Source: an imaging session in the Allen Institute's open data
# Cells that fire after the picture has gone, in a mouse that ran instead of answering

A picture appears for a quarter of a second, then the screen turns grey. In the patch of visual cortex described here, a few excitatory neurons fire at once. A different few wait until the picture has vanished, and then fire into the blank. They are nearly as particular about which picture it was, and they make up half of all the dependable cells.

The mouse, meanwhile, was hardly doing its task. It was supposed to lick when the picture changed, but it spent most of the hour running and answered only 15 of 300 changes. The new picture could be read from its cortex on 96% of the changes it let pass, and its legs often checked their stride. The session shows a sensory circuit working well while licking had all but lost its tie to the pictures.

## The circuit and the experiment

Layer 2/3 of the primary visual cortex receives visual signals largely through layer 4, combines them through local excitation and inhibition, and passes the result to other cortical areas. The Allen Institute imaged 556 of its excitatory neurons, 175 micrometres below the surface, in one male mouse aged four and a half months. The cells made GCaMP6s, a protein that brightens with the calcium admitted by spikes and fades over one to two seconds. "Firing" below means a fresh, abrupt brightening of roughly 20% or more, so isolated spikes will often have been missed.

For an hour, one of eight natural pictures flashed every 0.75 seconds. It stayed for at least ten beats before another took its place. A prompt lick at the change earned water, while licking too early postponed the change. Five extra changes near the start came with free water, and about 4% of flashes were skipped. These pictures were the mouse's second set, already seen in four earlier sessions. Five minutes of grey screen came before and after the task, and ten showings of a 30-second film ended the session. All measurements below come from this one animal on this one day.

## A small minority does the dependable work

On an average flash and the gap after it, fewer than six cells fired, about 1% of the population, or nearly 2% if somewhat smaller brightenings are counted. The median cell fired about 18 times in the whole hour. Even so, 313 cells (56%) favoured some pictures over others by more than chance. Most did so faintly, typically firing on only 3.5% of the showings of their best picture.

Sixty cells fired on at least one showing in ten. These reliable cells were 11% of the population and supplied 54% of its firing. For 52 of them, no second picture worked even half as often as the favourite. Each picture had its own team of 3 to 16 cells, and teammates lay no closer together than other reliable cells.

Such sparseness is expected near the top of the cortex, where fewer cells respond than in layer 4 (O'Herron and colleagues, eNeuro, 2020). The likely cause is that strong inhibition keeps a cell below threshold unless a picture closely matches its inputs.

## Half of the reliable cells fire in the gap

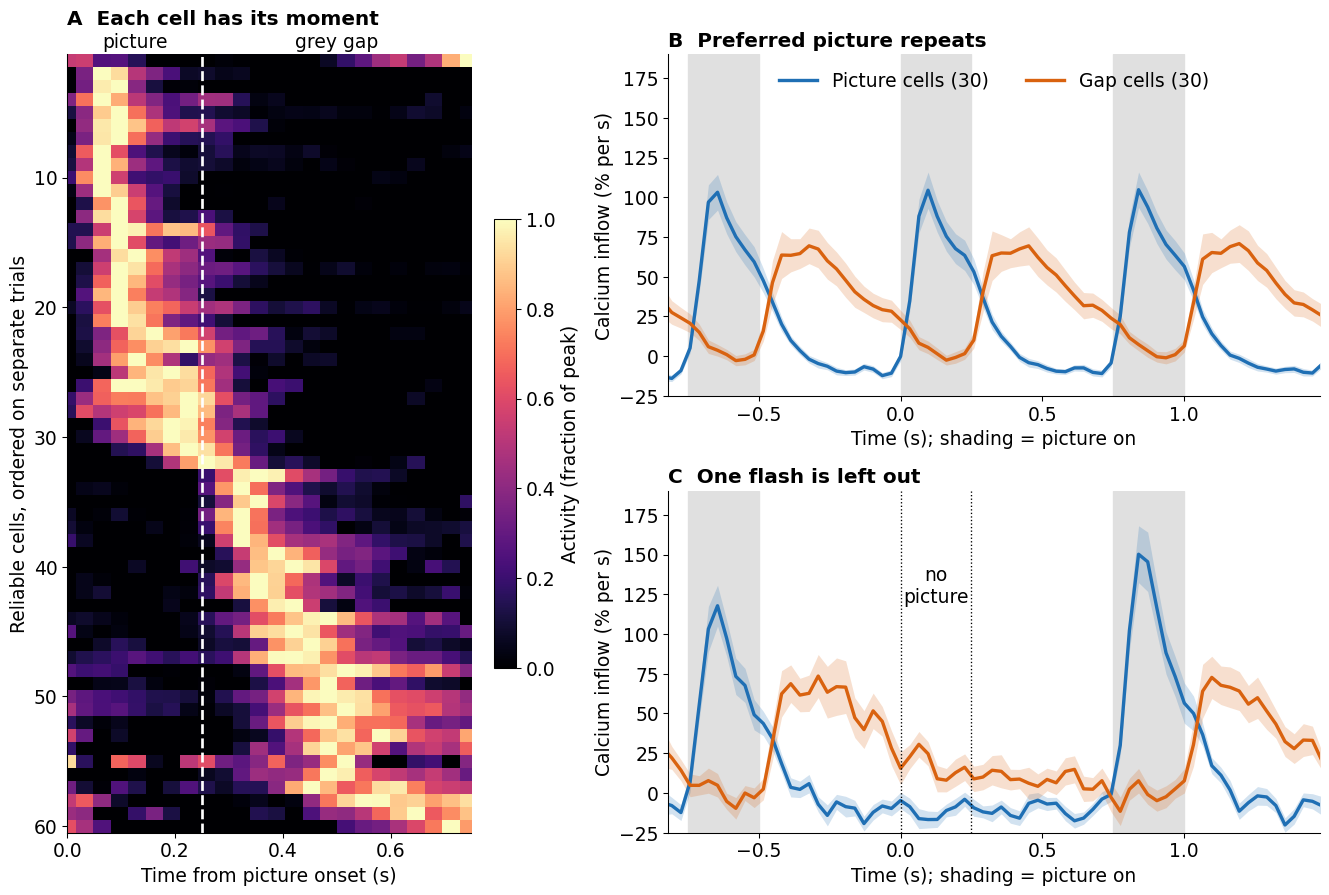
Thirty reliable cells, here called picture cells, peaked while the picture was on, typically 0.10 seconds after it appeared. The other thirty, the gap cells, peaked after it had gone, typically 0.45 seconds after it appeared. Their peaks were staggered from just after the picture's end to the brink of the next flash, so the two groups form one nearly continuous sequence (panel A). They took turns, with gap cells falling quiet during each showing of the very picture they preferred (panel B).

A gap cell fired after 28% of the repeats of its favourite and after 2% of other pictures. For picture cells the figures were 31% and 1%. Every picture had at least one gap cell, although about a third of them shared a single favourite. The gap cells alone identified the picture on 74% of flashes, against 86% for the picture cells and 12.5% for guessing.

The timing was a stable trait: 57 of the 60 cells fell in the same group in both halves of the hour. Relaxing the standard for reliability gave much the same split, with 56 gap cells among 114. The late firing cannot be the indicator's afterglow, because the brightening itself began late. It appeared in the uncorrected fluorescence of 29 of the 30 cells, and it was undiminished on flashes free of licks and rapid eye movements.

Gap cells might have been anticipating the next flash, but two observations argue against that. They fired just as often after the first showing of their picture, before any run of it was established. And when a flash was skipped, they did not keep the beat: their chance of firing in the following gap fell from 27% to 3.5% (panel C). The population as a whole also quietened during a skipped flash, from 5.6 active cells to 3.0, although 14 cells fired more than usual.

The simplest explanation is that gap cells respond to the picture's removal. Wherever a picture is dark, the return to grey is a brightening, and the reverse, so its disappearance is a patterned stimulus in its own right. Release from inhibition could add to this, since in anaesthetised mice pyramidal cells in this area can rebound after inhibitory neurons are artificially driven (Shapiro and colleagues, Journal of Physiology, 2025). Because every flash lasted equally long, this session cannot separate a response to removal from a long fixed delay. Either way, fresh firing represents the last picture through much of the blank. Whether the brain uses it as a memory is unknown.

## A change brings a peak, a dip and a slow recovery

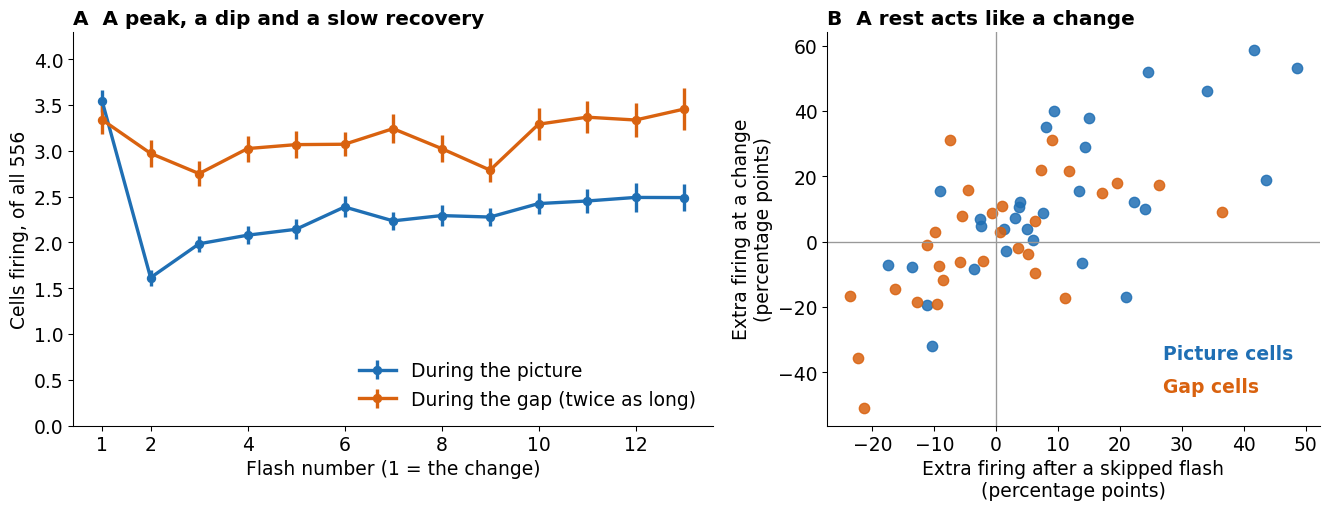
Adaptation usually suggests a response that shrinks with each repetition. Here the whole loss came in one step, and part of it was then regained. On average 3.6 cells fired during the first flash of a new picture and only 1.6 during the second. By the tenth to fifteenth flashes the number had climbed back to 2.5 (panel A). Firing in the gaps varied much less, at 3.4, 3.0 and 3.3 cells for the same flashes.

After allowing for running, pupil size, licking and time in the session, the late flashes recruited about 40% more cells than the second, with a 95% confidence range of 27% to 60%. It was not just calcium piling up in busy cells. Cells outside the reliable group, starting from rest, showed the same dip and recovery more strongly.

A new picture was not needed to strengthen the response. Picture cells fired on 31% of ordinary repeats of their favourite and on 44% of changes to it. After one skipped flash they fired on 41%, although the picture was the same as before. Lengthening the blank from 0.5 to 1.25 seconds thus reproduced much of the effect of a change in these cells, and 50% to 70% of it across the whole population. The cells that gained most from a change also gained most from the rest, with a correlation of 0.55 (panel B).

Gap cells averaged 28% in all three conditions. Their average hides some variety, since five fired significantly more at a change and three significantly less. Among picture cells, nine fired more and two less. The groups therefore overlap, and the evidence that they differ in their change response is only moderate when individual cells are compared.

These results suggest that much of the change response comes from inputs that have had time to rest. That fits earlier work on this task, in which a model with temporarily weakening synapses matched mice better than one holding the picture in sustained activity (Hu and colleagues, PLoS Computational Biology, 2021). Saturation of the indicator could mimic some of this, but gap cells carried more leftover calcium and showed no net effect.

Simple synaptic weakening does not explain the climb after the second flash. Other experiments have found both depressing and sensitizing adaptation in this cortex, governed by different inhibitory neurons (Heintz and colleagues, Nature Communications, 2022). One guess is that the burst at a change recruits inhibition that takes several seconds to subside.

## Eight cells nearly suffice, and the code lasts the hour

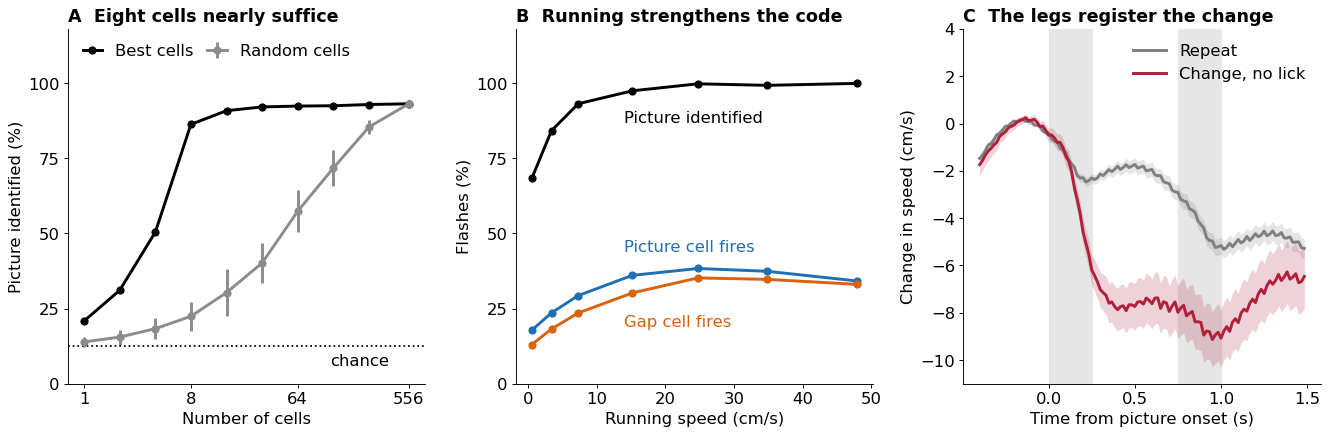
The whole population identified the picture on 93% of flashes, judged on stretches of the session not used to learn its patterns. The eight best cells, roughly one per picture, reached 86%, and sixteen reached 91% (panel A). This reading uses small signals as well as the large firing events counted above. Randomly chosen cells were far less efficient: eight gave 22%, 64 gave 57%, and it took 256 to approach the best eight. A downstream neuron would gain greatly from choosing its inputs well. Yoshida and Ohki likewise found natural images carried by a few highly responsive cells (Nature Communications, 2020).

The information was not confined to those few. The 496 cells outside the reliable group still identified 75% of flashes together, though some of that may be light leaking from active neighbours.

The code changed little over the hour, even as the pupil widened by 21%. Of the 60 reliable cells, 53 had the same favourite in the first and last quarters. During running, their chance of firing went from 38% to 34%, a difference within chance. Individual strengths did shift, with seven cells halving and five doubling. Yet patterns learned in the first quarter still identified 86% of all flashes in the last, and 98% of those during running. Preferences probably rest on wiring that an hour of repetition barely alters, particularly by a fifth session with the same pictures.

## Running more than doubles the reliable cells' response

What the hour did not do, a pause in running did within a second or two. Reliable cells fired to their favourite on 35% of flashes when the mouse ran faster than 20 centimetres per second, and on 15% when it stood still. Fifty-three of the 60 shifted in this direction, and both picture and gap cells took part. The benefit levelled off at about 20 centimetres per second (panel B).

The population identified 99.7% of flashes during running and 68% at rest. The resting cortex did not simply use a different code, since patterns learned only from stationary flashes did no better, at 69%. Its signal was fainter but mostly still there: a more sensitive reading, which takes the picture and the gap separately, recovered about 89% of resting flashes.

The drop in firing was nearly complete on the first flash of a stop, before the pupil had narrowed appreciably. During stops with no licking and a pupil as wide as in running, reliable cells still fired on just 14% of flashes. The same held when the brain was barely displaced sideways.

Running did not lift all activity. Overall firing was no higher during running on the final grey screen, or during the film. The reliable cells, however, fired roughly twice as often or more during running even on that grey screen, so their gain did not need a picture.

Better visual coding during running is well established, and has been attributed to more reliable single cells (Christensen and Pillow, Nature Communications, 2022). A fast signal tied to locomotion probably brings these cells closer to threshold, so that weak inputs succeed more often. Release from inhibition is one candidate, although its generality is disputed (Pakan and colleagues, eLife, 2016). This mouse did about 80% of its licking at under 5 centimetres per second, so licking and the strongest picture responses seldom coincided.

## The legs registered changes that the tongue ignored

The mouse licked more than 1,100 times during the hour, but seldom at the right moment. It licked after 6% of changes that followed a pause in licking, against 3% of comparable repeats. By that measure it hardly noticed them. Its cortex, however, carried the identity of the new picture on 274 of the 285 missed changes, and that identity was clear within 0.2 seconds. The population could also flag a change as such, catching 60% of the missed ones while mistaking 5% of repeats. The reliable few did this at least as well as all the weaker cells together.

The changes reached behaviour too. On 187 of them the mouse was running and did not lick at all. It slowed by an average of 7.6 centimetres per second, against 2.1 after repeats, and the two courses parted about 0.2 seconds after the picture appeared (panel C). It cut its speed by more than half on 31% of these changes and 14% of repeats. The contrast was strong in the first half hour, at 38% against 10%, and weak in the second, at 24% against 19%.

At least some misses were therefore changes that the animal had detected. The braking might be a startle-like reaction, or the first step of a trained stop-and-lick sequence that was never completed. Nothing here shows that these cells caused it. Their response was not consistently larger when the mouse braked, or on the few changes it answered. The failure to lick most probably arose beyond this circuit, in motivation or decision.

## Many silent cells were waiting for something else

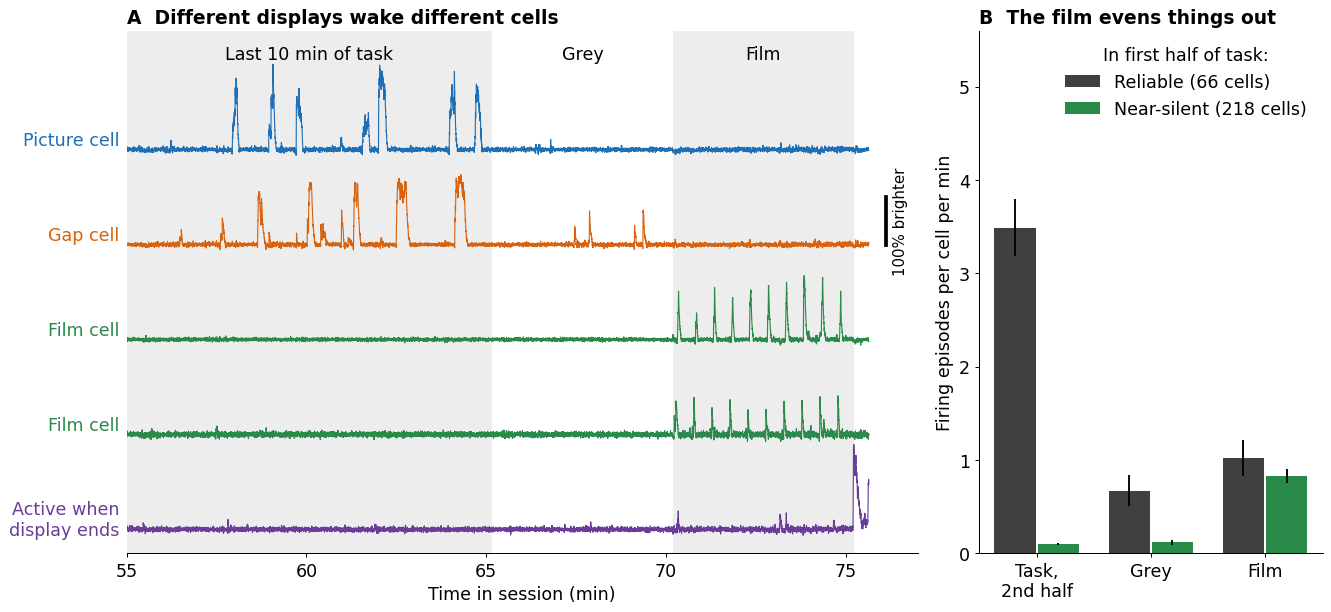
In the first half of the task, 218 cells fired five times or fewer. They stayed quiet through the second half, at 0.10 firings per minute, and through the grey screen. When the film began, their average rate rose eightfold, to 0.83. The 66 cells that had been reliable in the first half went the other way, from 3.5 to 1.0 (panel B). A 35-fold difference between the groups almost disappeared, and the awakening was just as large when only periods of running were compared. It was uneven, though: about four in ten of the quiet cells fired at most once in the film.

In all, 179 cells fired at repeatable moments of the film, including 62 of the near-silent ones. One cell had no detectable firing in the entire task, then responded on all ten showings (panel A). The film, which came last, probably supplied motion and shapes that eight still pictures lacked. Among these cells, being active or silent depended heavily on what was on the screen. Cells are found by their brightening, however, so any that stayed silent throughout are largely missing from the sample.

There remained 135 cells (24%) whose firing had no detectable tie to picture identity, flash timing or the film. Most fired too rarely for a preference to be established, and counting somewhat smaller brightenings shrinks the group to about 80.

The last seconds of the recording gave an unplanned hint about them. When the film ended, the pupil widened by 30% within three seconds and kept growing, which suggests that the screen went dark. Over the next 27 seconds, about 50 cells were brighter than in any equally long earlier stretch, and roughly 20 of them came from the group with no detectable tie. Other stretches set such a record for one or two cells on average, although one stretch of the film did so for 35. The event happened once, with neither the display nor running recorded, so darkness is only the likeliest cause. Some of the apparently unresponsive cells may have a stimulus, or a state, that the experiment never deliberately provided.

